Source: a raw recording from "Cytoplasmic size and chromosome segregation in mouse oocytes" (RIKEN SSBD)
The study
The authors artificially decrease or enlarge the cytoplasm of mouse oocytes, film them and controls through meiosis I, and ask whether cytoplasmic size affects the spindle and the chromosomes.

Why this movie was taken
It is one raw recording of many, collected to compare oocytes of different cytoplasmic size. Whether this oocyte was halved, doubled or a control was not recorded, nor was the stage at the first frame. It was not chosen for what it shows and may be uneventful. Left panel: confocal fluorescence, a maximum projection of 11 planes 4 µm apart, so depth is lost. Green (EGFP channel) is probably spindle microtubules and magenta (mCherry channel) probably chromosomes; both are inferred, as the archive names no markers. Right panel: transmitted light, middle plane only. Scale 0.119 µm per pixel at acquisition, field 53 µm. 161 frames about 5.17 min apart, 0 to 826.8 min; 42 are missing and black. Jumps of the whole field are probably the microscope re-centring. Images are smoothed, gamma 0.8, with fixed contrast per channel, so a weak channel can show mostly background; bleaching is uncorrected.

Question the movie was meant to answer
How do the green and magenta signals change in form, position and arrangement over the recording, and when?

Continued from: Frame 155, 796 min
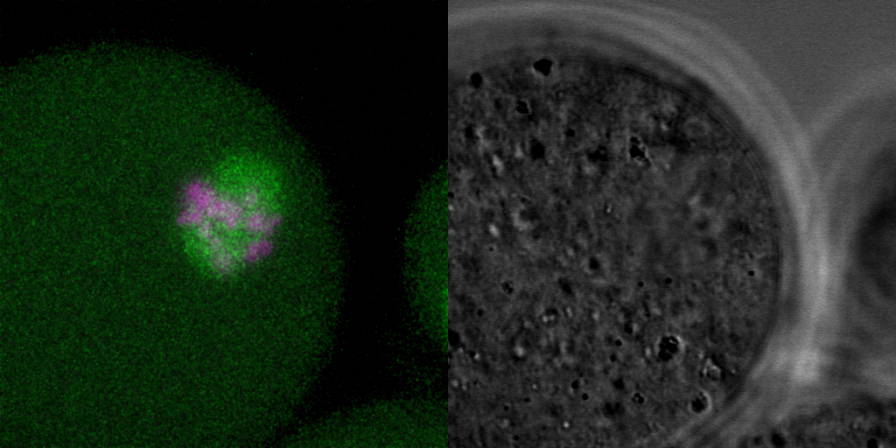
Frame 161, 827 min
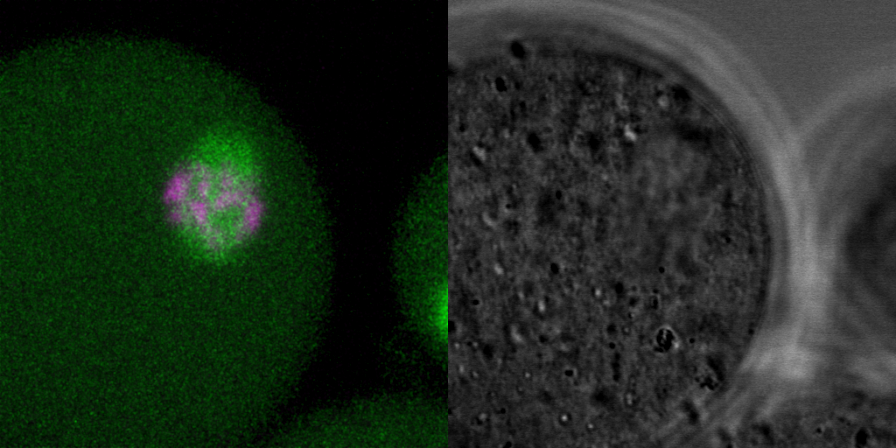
The oocyte is maintaining a bipolar meiosis II spindle with its chromosomes around the equator, but they have not settled into a tight plate or separated. The presumed microtubule reporter keeps broad ends on both sides of the chromatin, and the axis turns by roughly 20° while the array stays about 15–16 µm long. That persistence strengthens the bipolar reading at 796 min.

By 816 min several chromosomes appear as separate bodies elongated along the axis. These are probably sister-chromatid pairs pulled toward opposite poles while still joined. The belt narrows to about 6–7 µm at 822 min, then spreads to about 10 µm by 827 min, a reversal that tilt in depth explains more simply than lost alignment.

Mouse eggs normally arrest at metaphase II because Emi2 restrains APC/C. This oocyte may be approaching that arrest, but the recording ends too soon to show it. Its spindle centre remains about 11 µm from the nearest cortex. A bright microtubule-rich region enters view in the neighbouring cell, probably its own spindle.

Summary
The oocyte builds a spindle without centrosomes, uses it to separate homologous chromosomes, and discards one set in a polar body. At about 55 µm across it is small for a mouse oocyte (usually 70–80 µm, PMC4728387), so its cytoplasm was probably reduced. Near germinal vesicle breakdown (0 min), condensing chromatin lay in a mass with scattered strands. Microtubules appeared beside it by 10 min and multiplied by 26 min. They packed into a core edged by chromosomes at 36–52 min, gained an axis by 78–83 min and elongated into a probably bipolar spindle by 119 min. Motors and kinetochore attachments probably then drew the bivalents, with reversals, into a belt (196 min) and a narrower plate (258–269 min), while the spindle turned within the cell. The belt varied in apparent width for five hours, partly through tilt, and some bodies left the equator. The chromosomes were still one belt at 574 min but two sets by 584 min, and a polar body formed by 594 min. The retained chromosomes stayed condensed, gained new microtubules from 661 min, and occupied a probable meiosis II spindle at 796–827 min, without a second division.

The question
The movie answers this partly. The presumed microtubule signal changes from diffuse (0 min) to a central mass (36–52 min), an elongated array (78–119 min), a shorter barrel (269 min), a constricted midzone (594–646 min) and a second array (elongated at 682 min, spindle-like at 796–827 min). The presumed chromosome signal changes from a clustered mass to separate bodies (83 min), an equatorial belt (196–574 min), two sets (584 min) and a second belt (796 min). Anaphase timing is clear to within about 10 min. Projection leaves congression and spindle length uncertain. Sideways, the meiosis I spindle stayed 16–20 µm from the cortex after 165 min, but bivalents in focus where the cell outline was blurred suggest it was displaced in depth. Copy number is unresolved, and one oocyte of unrecorded treatment cannot show an effect of cytoplasmic size.

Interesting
1. One chromatin body stayed at the belt's rim, shifted toward a pole at 506–517 min, and merged by 574 min, just before anaphase. Its attachment may have kept the spindle checkpoint active. Against this, a few misaligned bivalents usually do not stop meiosis I in mouse oocytes (PMC3898714), although a smaller cytoplasm might strengthen the signal. Confidence is low, from one coincidence. Kinetochore tracking with Mad2 and securin reporters, with and without an Mps1 inhibitor, would test this.

2. The spindle axis swung through most of a right angle between 196 and 258 min, about 45–50° of it at 222–243 min, while a granule cluster stayed near the same cortex. Weak cortical anchoring or actin-driven forces could allow this. Confidence is moderate for rotation, low for cause. Three-dimensional pole tracking with actin disrupted would separate these.

3. The meiosis II array was about 15–16 µm long, against roughly 19 µm for the late meiosis I spindle. Fewer chromosomes, less available tubulin or incomplete assembly could explain this. Confidence is low because tilt matters. Three-dimensional lengths at metaphase II, compared across oocyte volumes, would test it.

